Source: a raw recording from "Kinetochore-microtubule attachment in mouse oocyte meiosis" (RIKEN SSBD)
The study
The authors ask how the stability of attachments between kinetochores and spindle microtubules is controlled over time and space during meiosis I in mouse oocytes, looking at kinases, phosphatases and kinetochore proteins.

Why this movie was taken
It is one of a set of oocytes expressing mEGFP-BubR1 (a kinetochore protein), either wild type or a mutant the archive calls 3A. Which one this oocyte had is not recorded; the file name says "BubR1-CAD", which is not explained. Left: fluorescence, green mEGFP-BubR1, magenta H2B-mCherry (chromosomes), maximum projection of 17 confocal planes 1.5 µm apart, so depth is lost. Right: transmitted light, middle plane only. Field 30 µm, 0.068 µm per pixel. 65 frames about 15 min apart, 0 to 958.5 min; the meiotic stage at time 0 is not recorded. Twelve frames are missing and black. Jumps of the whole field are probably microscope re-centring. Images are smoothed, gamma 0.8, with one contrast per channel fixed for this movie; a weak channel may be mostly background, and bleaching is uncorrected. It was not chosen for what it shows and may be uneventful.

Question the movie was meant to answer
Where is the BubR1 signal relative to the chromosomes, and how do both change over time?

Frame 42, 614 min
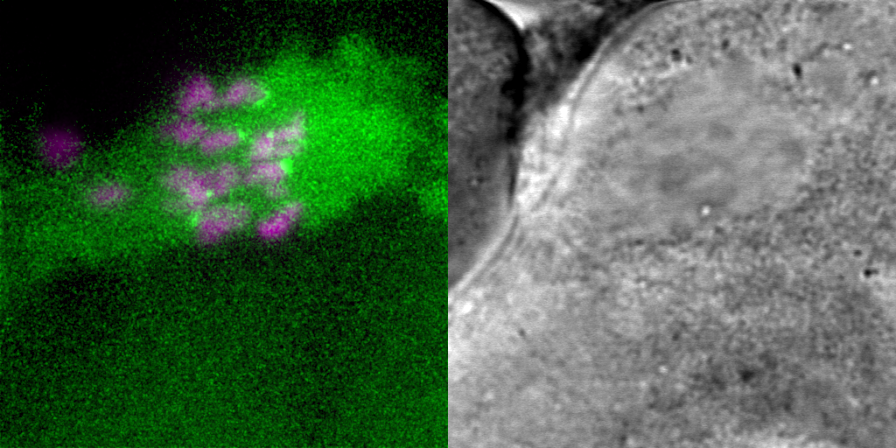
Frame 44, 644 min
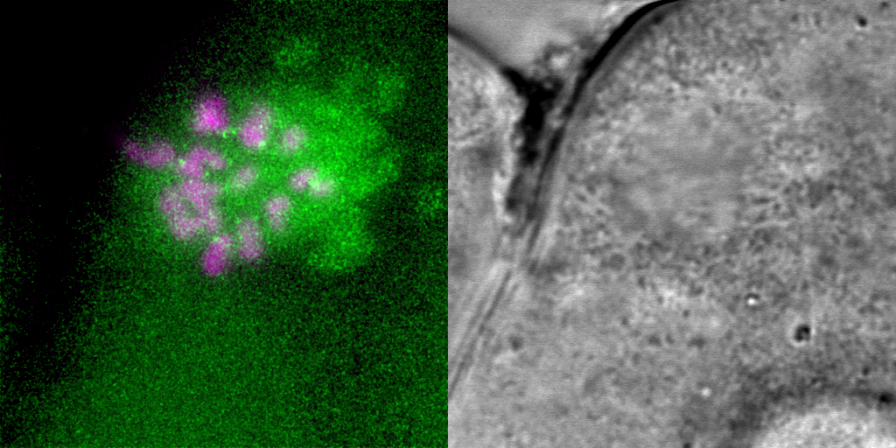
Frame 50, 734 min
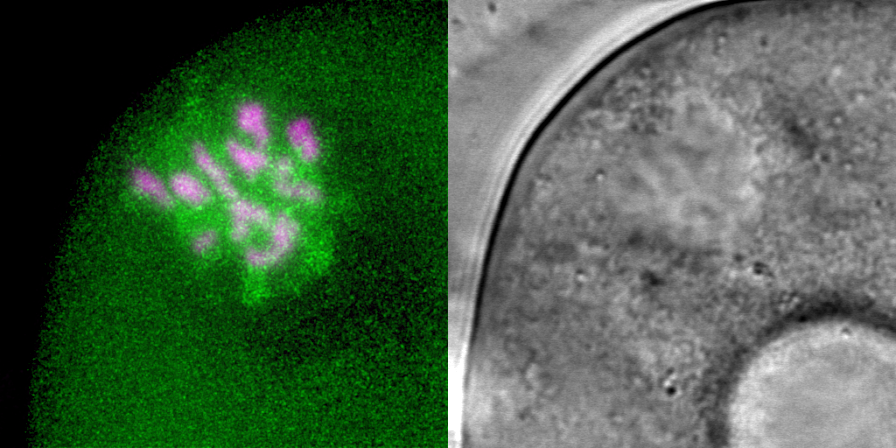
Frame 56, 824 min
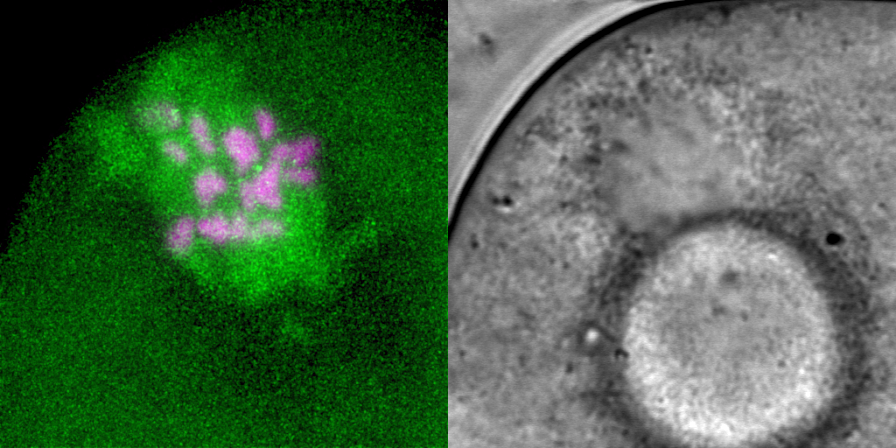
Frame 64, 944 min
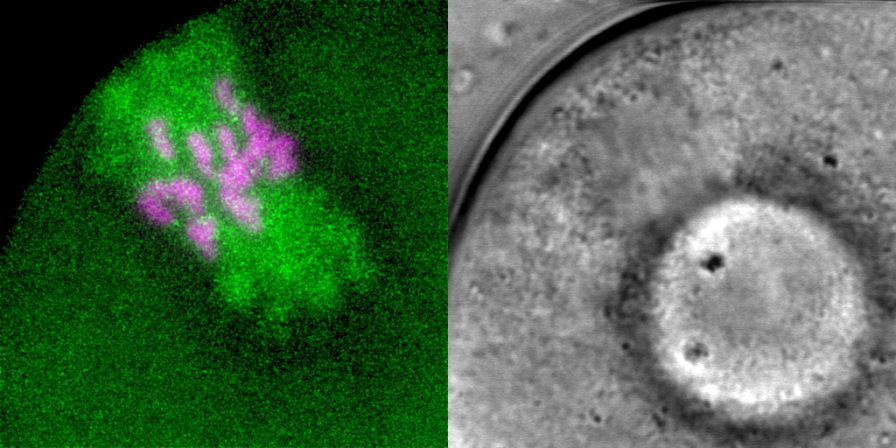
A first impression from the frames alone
Unaligned meiosis II chromosomes carry very little kinetochore BubR1 despite abundant diffuse reporter. Seen: from 75 to 225 min, scattered or poorly aligned bivalents carry many bright mEGFP-BubR1 spots. From 614 to 958 min, chromosomes are again scattered or staggered, yet only a few small spots appear, while diffuse reporter near them is bright. Known: BubR1 is expected at kinetochores with weak attachments. Inference: loading sites may be fewer or less phosphorylated in the second division, attachments may satisfy the checkpoint without congression, or the expressed version may bind poorly. Bright surroundings and dim spots at depth could hide part of the signal, but general loss of reporter does not explain it because the diffuse pool persists.

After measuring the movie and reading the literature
Fewer BubR1 kinetochore spots in meiosis II
In this mouse egg, BubR1 dots on chromosomes are plentiful early in the first division and few in the second, where they reappear only briefly; smaller kinetochores and a brighter background could account for much, but not certainly all, of the difference.

Attachment state, individual sister kinetochores and genotype could not be tested, so this report establishes counts of visible dots and not their cause.

The first reader noticed that second-division chromosomes in this mouse oocyte carry few BubR1 dots although diffuse reporter is abundant. The drop is real: a median of 30 dots per frame in prometaphase I, 16 in late MI, 1 in telophase, 8.5 at 614-659 min, then 3. The lower second-division count holds in 3 of 3 dividing oocytes; a fourth, L14, shows no anaphase. The diffuse signal near chromosomes rises from 66 to about 120, so reporter loss is not the reason.

The reading is less secure. Kinetochores can reload. In L9, where scattered second-division chromosomes were well sampled, 83 dots over 7 frames compare with 1.0 expected from matched background. In the main oocyte the reload is secure in one frame, at 614 min (8 against 0.3), and in L7 in one frame (7 against 0.0). Later main frames hardly exceed bright specks elsewhere in the spindle, which favours the first reader.

'Unaligned' is right for roughly 614-660 min. Prometaphase II lasts 70 ± 20 min in published tracking (PMC6680117), and by about 850 min a bipolar spindle holds the chromosomes in its middle, with stragglers. Between, the axis cannot be read.

The divisions are not equally visible. These are maximum projections of 17 planes, smoothed and clipped, so a rising background hides weak dots, and 2D counts merge or miss kinetochores. In MI one dot is a fused sister pair; in MII sisters separate, so each should be about half as bright (established, not measured here). Pasting half-bright dots into the main movie predicts 13.8 early and 8.5 late; 7.5 and 3.6 are seen. Full loading is disfavoured, yet the counts are also below half loading. L7 is far below (2.8 against 30.8), but its chromosome channel is three times dimmer. L9 is above (11.9 against 6.2).

Two supports failed when checked. L9's later decline is mostly explicable by masking (3.8 seen, 5.2 expected if early dots persisted), and so is much of L14's late fall. By contrast, loss in telophase and decline into late MI exceed masking in 3 of 3.

Fixed-cell work already shows BUBR1 in human oocytes (PMC5347135) and Bub3 in mouse (PMC2765619) leaving and returning in the second division. What is left is a live series in three oocytes. The source abstract concerns MI; the paper was not available. Genuinely weaker BubR1 loading in meiosis II remains possible, about 15%.

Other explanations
1. BubR1 per sister kinetochore is truly lower in meiosis II (about 20%). For: main and L7 fall below the half-amplitude expectation. Against: L9, the best-sampled prometaphase II, has 11.9 spots vs 6.2 expected at half and 10.4 at 0.75 amplitude. L7 is a poor witness: H2B is 0.30-0.35 of its prometaphase I level, so light is probably being lost, although its background there is low.

2. Depth, projection and background masking as the main cause (about 15%). For: it can explain most of the late L9 count (full-amplitude recovery 0.24, expected 5.7, seen 3.8). In L14, without division, late recovery is 0.46, expected 12.5, seen 7.4, so much of its late fall is masking too. Against: main full-amplitude spots should still give about 20.

3. Poor binding of an expressed mutant (about 5%). The same reporter gives 30 spots in prometaphase I; a stage-specific effect is open because genotype is unrecorded.

4. Reporter loss or bleaching (very unlikely): background near chromosomes rises from 66 to about 120.

5. Checkpoint satisfied without congression: not testable here.

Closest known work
Nearest: PMC5347135 (opened, passages). Human oocytes, fixed: BUB1 and BUBR1 are weak in anaphase/telophase, recruited again at late prometaphase II and kept at MII kinetochores. Same: loss then return. Differs: human, antibody, BUBR1 kept at MII; no MI versus MII amount per kinetochore in the passages read. New here: only a live, same-oocyte series of mEGFP-BubR1 through both divisions in 3 dividing mouse oocytes.

PMC2765619 (opened, passages): mouse, fixed, Bub3. Present in prometaphase I, absent at MI and AI/TI, back at kinetochores at MII. Differs: Bub3, and clearly positive at MII.

PMC6680117 (opened, passages): live mouse chromosome tracking; prometaphase II 70 ± 20 min against about 4 h in MI. Supplies timing; no BubR1 localisation found.

PMC12436617 (opened): Mad2 high in prometaphase I, reduced in metaphase I. PMC11442388 (opened): Aurora B/C relocalises between prometaphase II and MII; no BubR1 localisation found. PMC4439927 (BubR1 in mouse oocytes): not open.

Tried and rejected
Threshold 30 counted mostly noise in late frames, so 42 was used with background controls. L14 as evidence that low counts need no second division: weakened, since masking explains much of it. L9 as evidence that BubR1 falls with alignment in meiosis II: withdrawn, since masking explains most of it. Spindle-axis alignment unreliable in frames 43-52. H2B brightness not used as a numerical depth correction, since second-division chromosomes have half the DNA. Pasting by maximum carries template background and is approximate. Red equals blue in every frame, so channels separate. Genotype could not be inferred.

